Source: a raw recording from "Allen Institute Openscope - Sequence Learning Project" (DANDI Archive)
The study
Head-fixed mice on a running wheel passively watch three 2 s greyscale natural movie clips (A, B, C) while two-photon imaging samples four visual cortical areas at two depths each, before, during and after training on the fixed order A-B-C. It asks whether neurons come to predict a learned sequence, and whether this is common to several areas.

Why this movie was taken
It is a random-order session with no earlier training on record, 38 min in. Awake male mouse 690567, Cux2-CreERT2;Camk2a-tTA;Ai93 (GCaMP6f in upper-layer excitatory neurons, brighter when a cell fires); posteromedial visual cortex (PM), 175 µm deep. Left: fluorescence. Right: dF/F against each pixel's median in this clip, 0% black to +46% white; flickering speckle is noise. 142 frames, 0-59.32 s, about 0.42 s apart, each averaging 4 raw frames; motion-corrected, smoothed, 1.21 µm pixels. Brief events are blurred and decreases do not show on the right. Onsets (s): A 10.8, 18.8, 28.8, 46.8, 52.9, 56.9; B 2.8-8.8 (four in a row), 24.8, 32.8, 40.8, 50.8; C 14.8, 16.8, 20.8, 42.8, 48.8, 58.9; otherwise grey. Running is mostly 27-55 cm/s, slower at 12-18 s (1, then 15) and 45-48 s (9).

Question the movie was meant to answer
Which cells change brightness, when, and is there any relation to clips, grey screen or running?

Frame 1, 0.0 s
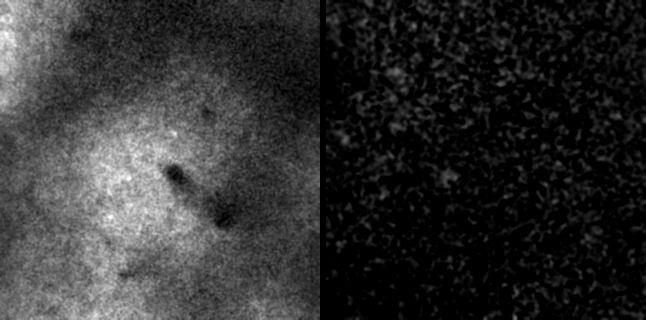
The tissue is layer 2/3 of posteromedial visual cortex, a higher visual area, where Cux2-lineage excitatory neurons carry GCaMP6f. When such a neuron fires, calcium enters through voltage-gated channels, binds the sensor and brightens it within tens to hundreds of milliseconds, so somatic fluorescence follows spiking with a lag and a slower decay. Dendrites and axons packed between the somata add a diffuse neuropil glow. In other work, PM neurons respond to moving patterns, and running and arousal alter firing across visual cortex. Because the clips come in random order with no earlier training on record, responses here would give a baseline before any learned A-B-C prediction.

The mouse now faces a grey screen, 2.8 s before the first clip, and the local population is mostly quiet. Neuropil glows unevenly, with few distinct somata; the dark elongated gap is probably a blood vessel, which contains no sensor, and the broad dark band is probably the shadow of a larger surface vessel. Against each pixel's median, most of the field shows only noise. One compact patch beside the vessel, over a small bright spot, is slightly raised and may be a weakly active neuron, but a single frame cannot separate this from noise, nor link it to running.

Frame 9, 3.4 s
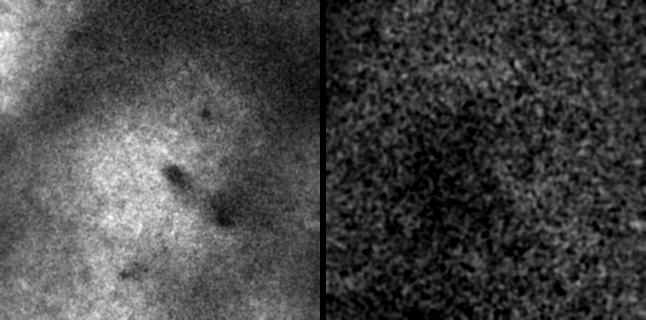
No single neuron stands out as answering clip B, 0.6 s after its onset. Instead the whole field rises together between 2.9 and 3.4 s, after a low point at 2.9 s. Synchronous input to the neuropil, driven by the clip or by arousal, could produce such a rise. However, it is weakest over the brightest neuropil and reaches into the shadowed band and along the vessel, where there is little or no sensor. That pattern fits added light better, perhaps from the stimulus screen, or a small shift in depth, so I would not read it as population firing. Whether it recurs at other clip onsets will help decide.

Earlier, on grey screen, the patch beside the vessel stayed raised through 0.4 s, as did a second one near the shadow's edge, and both were gone by 1.3 s. Two neurons were therefore probably weakly active before any clip, which points to spontaneous firing. Their link to running remains untested.

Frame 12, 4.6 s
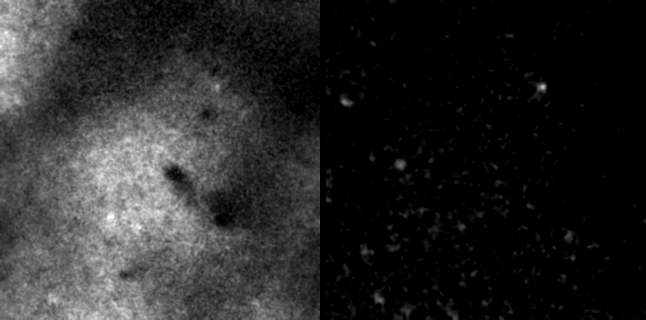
Individual neurons now stand out for the first time since the clip began, in the last 0.6 s of the first clip B. At 4.2 s a few somata brighten, including one near the shadow's edge, one in the brightest neuropil and one further toward the lower left. By 4.6 s the shadow-edge cell is brighter still, the others have faded, and two new cells appear, one in the bright patch beyond the shadow. The shadow-edge cell's arc at 4.2 s suggests cytoplasmic sensor around a dark nucleus. Its rise over two frames, while its surroundings dim, fits calcium entry during spiking.

These staggered, sparse signals could mean that different neurons prefer different moments of the clip, or fire spontaneously during running; the next three B presentations can test this.

The field-wide elevation disappears by 4.6 s, including in the shadow. Such a drop is too fast and uniform for sensor decay, strengthening the case for screen light that varies with clip content.

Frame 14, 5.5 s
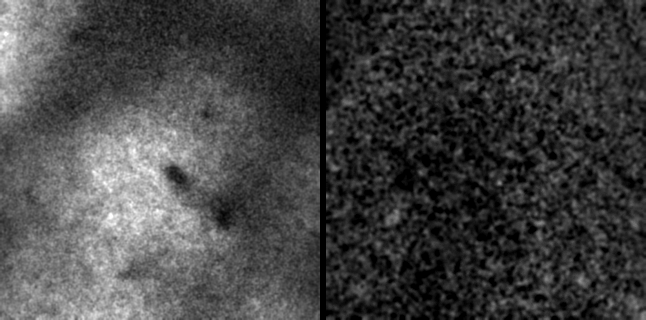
The few neurons that stood out at the end of the first clip B fall silent as the second B begins at 4.8 s. The shadow-edge cell loses its signal within one frame, by 5.0 s, and the others fade with it. GCaMP6f can decay that fast after a brief burst, so an end to firing is enough to explain the loss. The vessel's lower dark patch looks smaller by 5.5 s, but light added over the whole field fills it in; the underlying tissue pattern is unchanged, so nothing here points to a depth shift, and the shadow-edge cell's rise still reads best as spiking.

At 5.5 s, 0.7 s into the clip, the field-wide rise returns at nearly the same clip phase as before, and by a similar amount in the shadow as in the brightest neuropil. Sensor-driven firing would add more where there is more sensor, so this still suits screen light better than synchronous firing. No neuron clearly responds to early B yet; a soma at the field's far edge is raised by only about 10% at this phase, as at 3.4 s, barely above noise. The clip's end, near 6.6 s, will show whether the same cells return.

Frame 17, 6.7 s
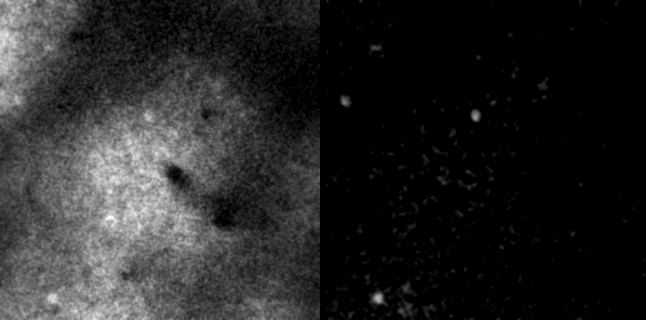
A few neurons brighten one after another through the second half of the second clip B, probably in short bursts, and two of them repeat from the first B. One at the lower-left side of the bright neuropil rises by about 33% at 5.9 s and fades by 6.3 s, when another flares at its upper edge; neither stood out in the first B. By 6.7 s that one has dimmed too, and the signal is in three others: at the upper side of the bright neuropil, in the bright patch beyond the shadow, and at the lower left. The patch and lower-left cells occupy the same sites that brightened at 4.6 s, hinting at late-B neurons, but two trials cannot exclude chance. The first B's shadow-edge cell is only weakly raised this time.

The vessel's dark patch looks larger at 6.7 s because the field-wide glow vanishes, shadow included, at nearly the earlier clip phase. That again favours screen light over population silencing. Three compact cells still rise above this darker background, so their firing is credible. A ring-shaped soma with a dark nucleus at the neuropil's lower edge shows only a slight rise.

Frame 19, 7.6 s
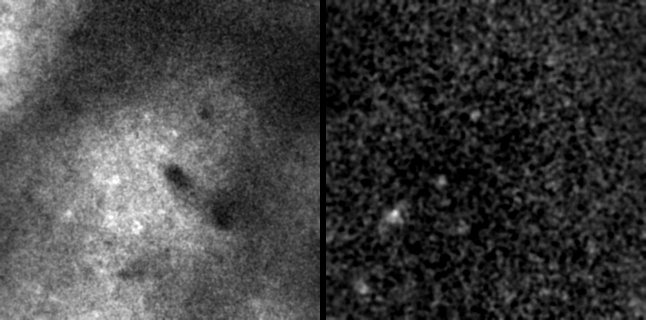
The neuron on the far side of the bright neuropil from the vessel fires again 0.8 s into the third clip B, which began at 6.8 s. Its site is dark in dF/F at 7.2 s, then by 7.6 s holds a small bright core with a hazy surround, perhaps a soma with nearby processes. It is the site that brightened 1.1 s into the second B, so a mid-B response is possible, although it did not stand out in the first. Weaker spots appear within the bright neuropil and at the lower left, beside rather than on the cell active at 6.7 s.

That earlier lower-left cell is nearly gone by 7.2 s and the one beyond the shadow is fading, whereas the cell at the upper side of the bright neuropil decays stepwise, from 28% to 20% to 16%. Such a graded loss fits calcium clearance after a burst.

The field-wide rise returns for a third time at this clip phase, shadow included, further supporting screen light. The changing outline of the dark gap below the neuropil goes with that light rather than with a shift in depth.

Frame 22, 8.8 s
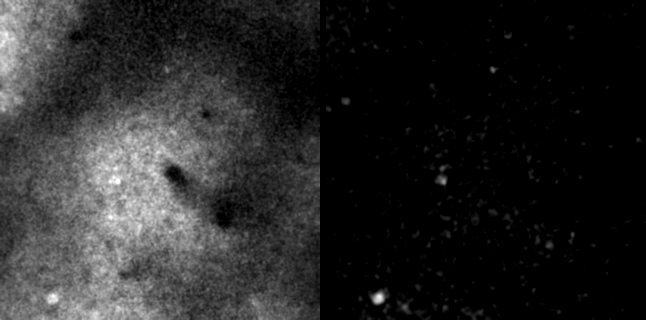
Neurons fire in a staggered relay through the third clip B rather than together. The cell on the far side of the bright neuropil dims by 8.0 s and is gone by 8.4 s, a stepwise loss that fits calcium clearance after its burst. Meanwhile a ring-shaped soma at the lower edge of that neuropil peaks at 8.0 s, its cytoplasm bright around a dark nucleus, and fades by 8.8 s. At 8.4 s a soma inside the shadow rises by about 20%, at a site also weakly raised 1.1-1.5 s into the first two Bs.

At 8.8 s, as B gives way to the fourth B, the lower-left soma brightens within one frame by about 40%, probably a burst as the clip ends. It occupies the site active at the end of the first two Bs, so one neuron is probably answering late B each time. A cell in the bright neuropil returns, and small spots appear at the shadow's edge and at the earlier site in the patch beyond it.

The field, shadow included, darkens as deeply as at the end of the second B, again fitting screen light; local brightening against this drop makes the lower-left cell's firing credible.

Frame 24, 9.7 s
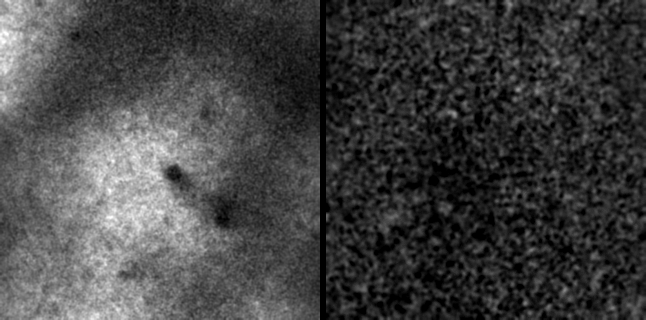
The neurons that brightened at the end of the third clip B lose their signal early in the fourth, and no cell takes over convincingly. The lower-left soma, one of the strongest so far, falls from about 40% to 7% by 9.3 s, a brief burst whose calcium clears within a frame or so. The tissue pattern stays the same while it does, so its loss reads as an end to firing rather than a change of focus. The cell in the bright neuropil dims more gradually, still weakly raised at 9.3 s and gone by 9.7 s, which also fits calcium clearance. A faint spot beside the patch beyond the shadow appears only at 9.3 s, too weak to call a response. The far-edge soma is raised by about 10% at 9.3 s, as early in the first two Bs, but that is still close to noise.

The field-wide rise returns at 9.3 s for a fourth B, again including the shadow and, relative to the local signal, weakest over the brightest neuropil. This still favours screen light over population firing. Such tight repetition at B's early phase contrasts with the sparse cells, and no strong early-B neuron has emerged.

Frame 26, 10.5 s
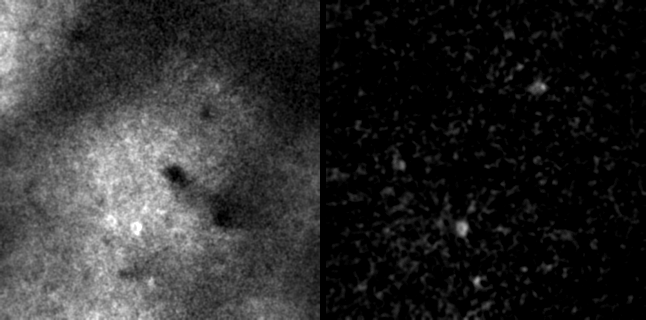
Several neurons brighten late in the fourth clip B, most clearly a ring-shaped soma at the lower edge of the bright neuropil. Its cytoplasm shows a faint ring in dF/F at 10.1 s, then brightens sharply by 10.5 s, 1.7 s into the clip. This two-step rise around a dark nucleus fits calcium accumulating during a burst. It is probably the cell that peaked 1.2 s into the third B. A second ring-shaped soma beside it shows little dF/F rise, so it may simply be well focused.

Near the shadow's edge, a soma brightens by about 18% at 10.5 s. It is the same site that fired late in the first B and weakly in the second, which makes a late-B neuron plausible; the spots near the shadow's edge late in the third B lay elsewhere. Inside the shadow, the soma seen at 8.4 s is again weakly raised. Weaker spots appear across the bright neuropil and below the dark gap, a different lower-left spot lasts one frame, and the lower-left cell of the earlier Bs stays quiet.

The field-wide glow falls again, shadow included. Losing screen light itself sharpens vessels and somata, so changes in the vessel need not mean a depth shift. Clip A, starting at 10.8 s, can test selectivity.

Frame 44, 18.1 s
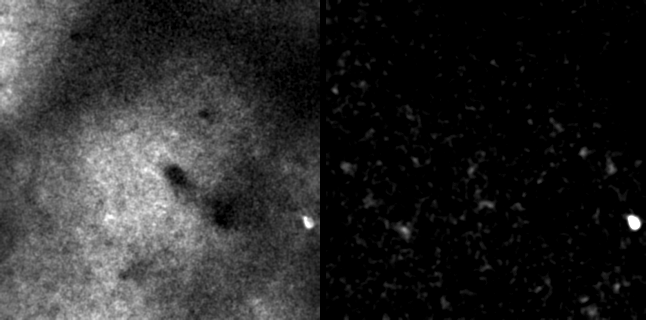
Individual neurons now signal far more strongly than during the B clips, and one becomes the best candidate so far for a clip response. Almost no cell stands out at 11.8 s in clip A, but at 12.6 s, 1.8 s into it, a soma near the shadow's edge doubles its fluorescence and another at the near margin of the patch beyond the shadow rises by about a third, so a late-A response is possible. As grey returns and the mouse nearly stops, one neuron in the bright neuropil flares at 13.0 s and is gone by 13.5 s, while two touching neighbours stay bright to 14.7 s and a soma deeper in the patch fires from 13.5 s. A's offset, slowing or spontaneous firing could each explain these, but stillness does not silence cells; the tissue pattern holds steady.

A neuron at the field's far edge, beyond the vessel, more than doubles 0.8 s into C, is nearly gone as that clip ends, and is equally bright 0.9-1.3 s into the next C. This fits calcium clearing and re-entering with repeated bursts, though two trials leave C selectivity unproven. A cell between it and the vessel rises more weakly in both. The cells near the shadow's edge at 12.6 and 15.1 s lie apart from the late-B soma there.

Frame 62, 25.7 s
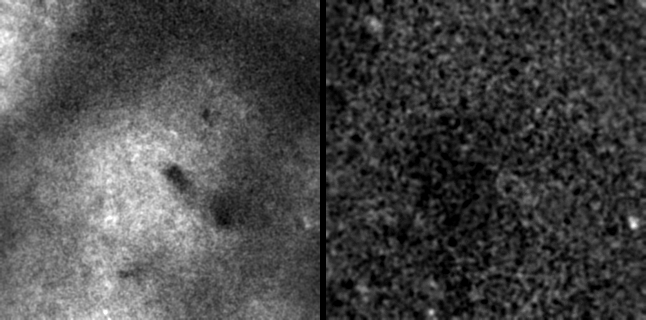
The neuron at the field's far edge fires again when C returns, but C is not the only clip that drives it. Its signal stays high through 18.5 s, clears early in A, reappears 0.7 s into C at 21.5 s at under half its former strength, and is gone by 23.1 s, just after the screen turns grey. At 25.2 s, 0.4 s into B, the same site brightens more weakly, so I would call it C-preferring at most. A cell between it and the vessel was raised 0.8-1.1 s into each C, and a close neighbour fires more strongly at 21.5 s.

Clip A brings back the soma near the shadow's edge at 20.6 s, 1.8 s into the clip, exactly as in the first A. Before it, about 1 s into A, a cell beside the vessel and a ring-shaped soma brighten. During grey, another cell beside the vessel flares at 24.4 s, and the soma in the patch that fired on grey at 13.5-14.7 s fires again from 24.4 s, before B begins; either is spontaneous or a delayed offset response. Running continues throughout, so it does not explain which cells fire.

The field-wide rise returns with B, now straight after grey, further favouring screen light.

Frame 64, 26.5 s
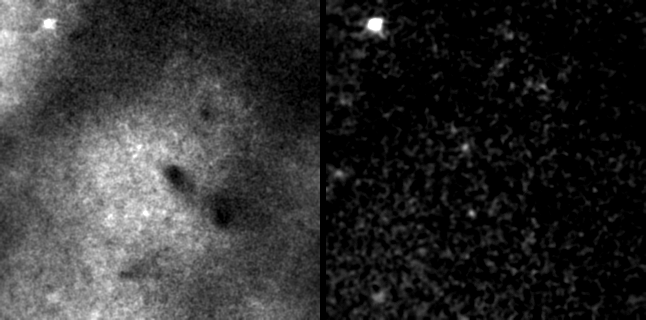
A neuron in the bright patch beyond the shadow fires increasingly strongly through the second half of this fifth clip B. Its soma is raised by about 19% 0.9 s into the clip, 52% at 1.3 s and 68% at 1.7 s, a graded rise that fits calcium accumulating over a burst. It continues while the surroundings darken and the tissue pattern holds still, so neither light nor focus explains it. However, this is a second bout: the same soma was already bright from 24.4 s, before B began, and it fired on grey at 13.5-14.7 s. It is therefore not a B-specific cell, and it lies about 100 µm from the patch cell active late in the first three Bs.

Better evidence for late B comes from weaker cells. The one at the upper edge of the bright neuropil flares 1.3 s into the clip, as in the second B and faintly in the fourth, and by 26.5 s the shadow-edge and lower-left somata are both raised again at their earlier sites.

The far-edge, C-preferring neuron loses its weaker signal by 26.1 s, consistent with brief activity. The field-wide glow collapses by 26.5 s, shadow included, again at B's late phase, as expected for screen light.

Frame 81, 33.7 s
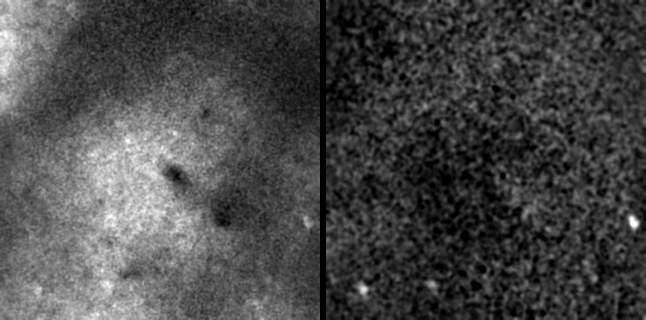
Clip A now recruits a far-edge neuron of its own. At 29.4 s, 0.6 s into the third A, a soma about 40 µm along the edge from the C-preferring cell brightens by about 43% and fades over the next frame or two. At 29.9 s a cell beyond the vessel peaks, together with the soma at the patch margin that rose late in the first A, so A too draws cells in sequence. Before that, the lower-left late-B soma peaks at 26.9 s as the fifth B ends, and the patch neuron stays bright to 27.3 s and is nearly silent by 27.8 s, consistent with calcium clearing. The grey periods are otherwise quiet.

The C-preferring far-edge neuron then fires 0.4-0.9 s into the sixth B, by about 40%, the same phase as in the fifth. It was faintly raised at this phase in most of the earlier Bs, so early B probably contains something that drives it weakly and variably. Two lower-left somata also brighten, the brighter beside rather than on the late-B site.

The field-wide light rises 0.2 s into A, collapses by 30.3 s and returns with B, shadow included, as expected if it follows screen content.

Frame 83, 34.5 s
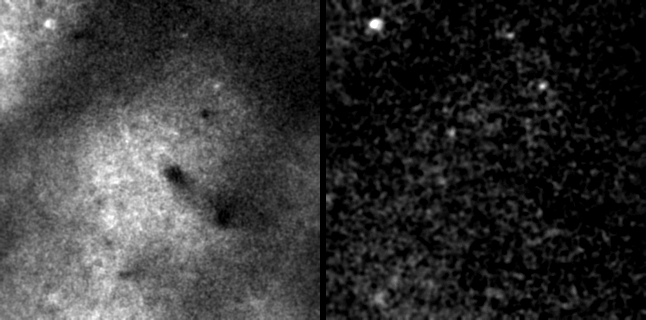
A small set of neurons marks the end of this sixth clip B, several at the sites that did so before. The shadow-edge soma rises by about 25% at 34.5 s, 1.7 s into the clip, as it did in the first and fourth Bs and weakly in others; no A or C clip has raised it, so it is now a good late-B candidate. The cell at the upper edge of the bright neuropil peaks 1.3 s into the clip, as in the second and fifth Bs, and the lower-left late-B soma begins to rise at 34.5 s.

The strongest signal is the neuron in the bright patch beyond the shadow, not distinguishable 1.3 s into the clip but raised by 56% at 1.7 s as the surroundings darken. It also peaked at 1.7 s in the fifth B, but there its activity had begun on grey and it was silent in the first four, so its tie to B is weaker than its brightness suggests.

The far-edge neuron falls to a faint trace by 34.1 s and is gone by 34.5 s, consistent with calcium clearing after an early burst. Different neurons thus mark early and late B, while the field-wide glow drops again, shadow included.

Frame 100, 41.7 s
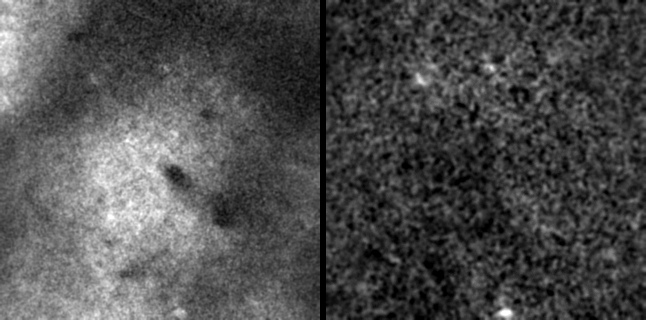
Individual neurons fire strongly in the 6 s of grey, so a movie clip is not needed to drive them. The lower-left late-B soma peaks at 34.9 s as B ends and then clears. At 35.8 s one of the two touching neurons in the bright neuropil that fired on grey after the first A is intensely bright; an elongated trace over both remains at 37.0 s, as expected when calcium clears after a burst. It may be a delayed offset response or spontaneous firing. A cell by the small dark vessel then rises from 37.4 s to a strong peak of about 55% at 38.3 s, too late for an offset response, and is nearly gone by 39.1 s.

Two spots in the bright patch beyond the shadow flare together at 36.2-37.0 s, fade, and return together by 40.4 s, while a soma near the shadow's edge climbs steadily to its peak at 40.4 s. The tissue pattern stays steady, so shared input is likelier than depth drift.

At 41.2-41.7 s, 0.4-0.9 s into B, a lower-margin neuron brightens from a silent baseline. The far-edge neuron is only faintly raised, so its early-B response is weak and variable. Field-wide light returns with B.

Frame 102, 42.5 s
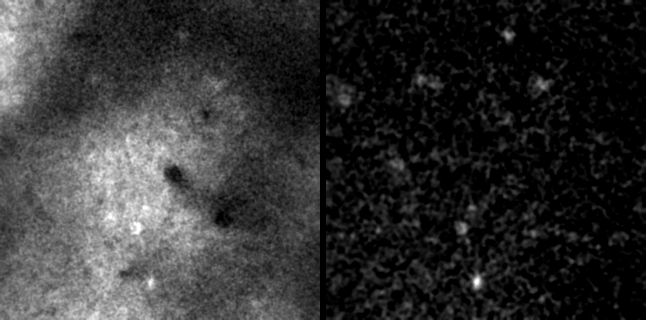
Several neurons fire late in this seventh clip B, with some regular members and some occasional ones. The regular ones are weak: the soma inside the shadow rises by about 20% 1.3 s into the clip, and the shadow-edge soma near the small vessel by about 14% at 1.7 s, each at the site and phase where it rose in earlier Bs. The lower-left soma and the one at the upper edge of the bright neuropil stay quiet this time, so participation and strength still vary between trials.

More strikingly, a soma below the dark gap is only moderately raised 1.3 s into the clip and strongly bright by 1.7 s, as expected if calcium accumulates during a burst. Just above it, a ring-shaped soma at the lower edge of the bright neuropil also brightens at 1.7 s. Both were raised at this phase of the fourth B, so their late-B responses recur but are not constant.

Another soma, on the shadow's other flank, stays raised at 42.1 s and weakens, but it had been active since grey. The lower-margin cell drops from 34% to 7% within one frame, as brief firing would. The field-wide light falls again, shadow included.

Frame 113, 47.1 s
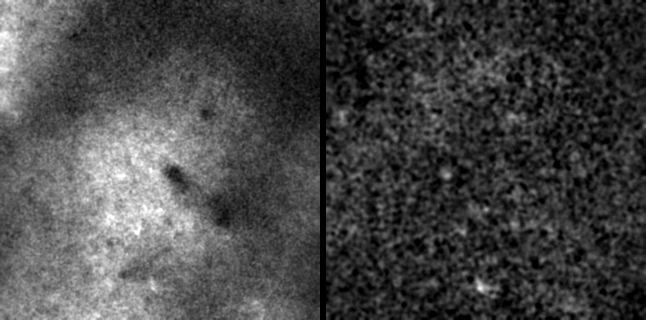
Different neurons carry clip C and the grey after it. The far-edge neuron is faint 0.5 s into C, brightest at 1.0 s and nearly gone by 1.8 s, and it has now fired in four of four C clips. Its B activity is weaker, so "C-preferring" remains the better label. Two somata, one at the lower left and one beyond the vessel, flare earlier in C, and a second neuron near the far edge joins at 1.4 s, so C recruits cells in sequence.

During grey, a soma in the bright neuropil is bright by 45.0 s, 0.2 s after C ends, stays intense through 46.7 s and leaves a trace at 47.1 s. Sustained spiking followed by calcium clearance fits this. It is one of the two touching neurons active on grey after the first A, and its clear signals so far have come on grey or as a fading trace just afterwards, so it may prefer the blank screen. The slow running here could contribute, but the mouse ran faster when this pair fired near 36 s.

As A starts, a soma below the dark gap brightens, at the site active late in the seventh B. The field-wide rise again fits screen light.

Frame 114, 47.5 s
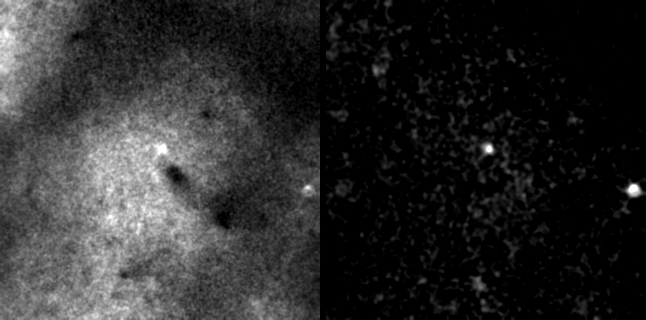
Two neurons fire abruptly and strongly 0.7 s into clip A: one in the bright neuropil at the vessel's upper end, the other at the field's far edge. Neither stands out at 47.1 s, yet both are intense in fluorescence and dF/F one frame later, as expected when a burst lets calcium in quickly. Their surroundings darken and the vessel keeps its outline, so neither added light nor a focus shift explains them well. Shared input could have recruited both, but one coincidence cannot show that.

The far-edge cell is not the C-preferring one, which lies about 40 µm away; it is the soma that fired 0.6 s into the third A, so it repeats with the same clip at the same phase. The cell at the vessel's end sits about 50 µm from the neuron that was active on grey, so it is newly recruited. The mouse is running slowly, whereas it ran fast during the third A, so running speed does not decide whether the far-edge cell fires.

The intense cell from the grey period loses its last trace, consistent with calcium clearance, while the soma below the dark gap fades to a weak residue. The field-wide drop includes the shadow, again fitting screen light.

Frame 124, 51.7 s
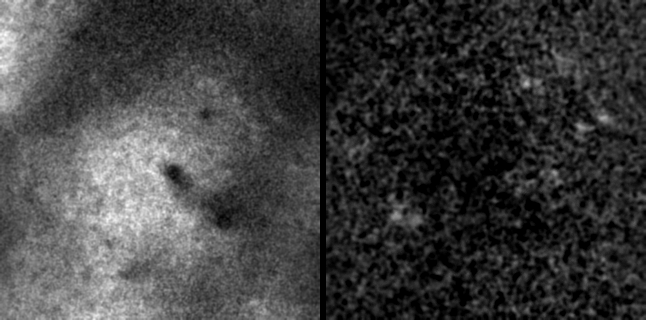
Different neurons again divide A and C between them, and C draws the far-edge neuron for the fifth time in five presentations. At 48.0 s, 1.2 s into A, a cell beside the vessel fires, as it did about 1 s into the second A. Both cells that burst early in A have cleared by 48.4 s, while the soma at the near margin of the bright patch beyond the shadow strengthens from 48.0 s to about 80% at A's end, then leaves only a trace 0.8 s later, as expected when calcium accumulates and is then removed. It lies about 27 µm from the patch neuron of the fifth and sixth Bs and is a separate cell; it also rose in the first and third As, so it is a good late-A candidate.

At 0.8 s into C, the far-edge neuron is intense and a cell beyond the vessel joins it. By 1.7 s the far-edge signal has weakened, while two clear somata nearer the field margins have brightened; both were also active late in the fourth C, and both fade as B starts.

By 0.9 s into B only weak spots remain, and field-wide light returns, shadow included.

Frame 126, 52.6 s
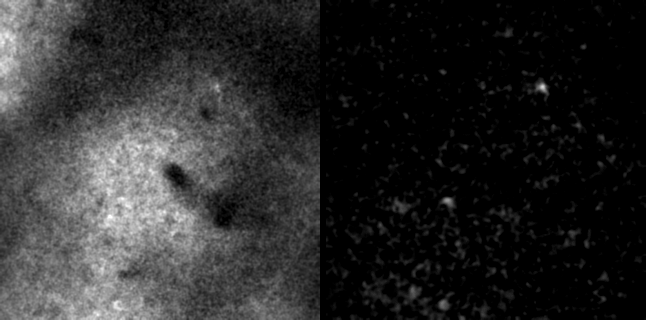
Late B again recruits its own small group in this eighth and last clip B, and the strongest members are repeats. Just beyond the small vessel, near the shadow's edge, a soma is a faint haze 1.4 s into the clip and raised by about 30% at 1.8 s, as expected if calcium builds up during a burst. It rises while its surroundings darken, so added light cannot explain it. The same site has brightened late in all or nearly all eight Bs, faintest in the third, and in no A or C, which makes it the most selective late-B neuron here.

The cell at the upper edge of the bright neuropil flares by about 36% at 52.2 s. Though it lasts one frame, it is no mere noise: it fired at this phase of the second, fifth and sixth Bs and weakly in the fourth. The soma inside the shadow is again weakly raised. A second soma in the lower bright neuropil appears at 52.6 s, and a ring-shaped cell at the lower margin stays weakly raised from 52.2 s, its dark nucleus visible.

The lower-left soma and the patch beyond the shadow stay quiet, so not every member answers each time. Field-wide light collapses again, shadow included.

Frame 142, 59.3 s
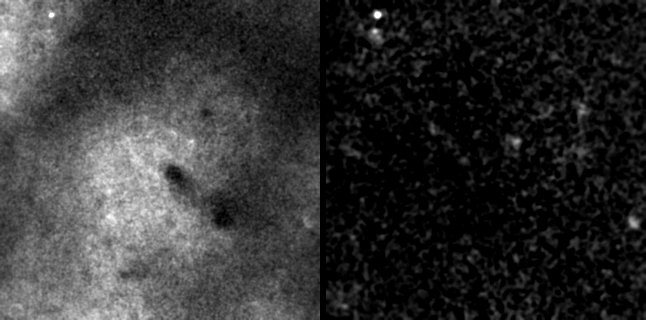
Clip A, here for the fifth time, recruits neurons that largely repeat. By 1 s in, a soma beside the vessel, one beyond it and one at the far edge are intense in dF/F, with the patch-margin soma weaker. The far-edge cell fired 0.5-1 s into the third and fourth As too; the vessel-side cell fired about 1 s into the second and fourth, and is not the one at the vessel's upper end that burst at 47.5 s. Both clear by 54.7 s, when a neighbour of the beyond-vessel cell fires, as late in the second A.

On grey, the soma that was bright at 45.0-46.7 s fires again at 55.5 s, 0.6 s after A ends, now with the mouse running fast; the population is then quiet. In the sixth A the vessel's upper-end cell flares at 57.6 s, the beyond-vessel cell at 58.1 s, and the patch-margin soma at its end, whereas the far-edge and vessel-side cells stay silent. These A responses recur but are not guaranteed.

At 0.4 s into C, a compact cell in the bright patch is intense and the C-preferring neuron is beginning to rise, but the recording ends. Sparse firing prevails, with no clear dependence on running.

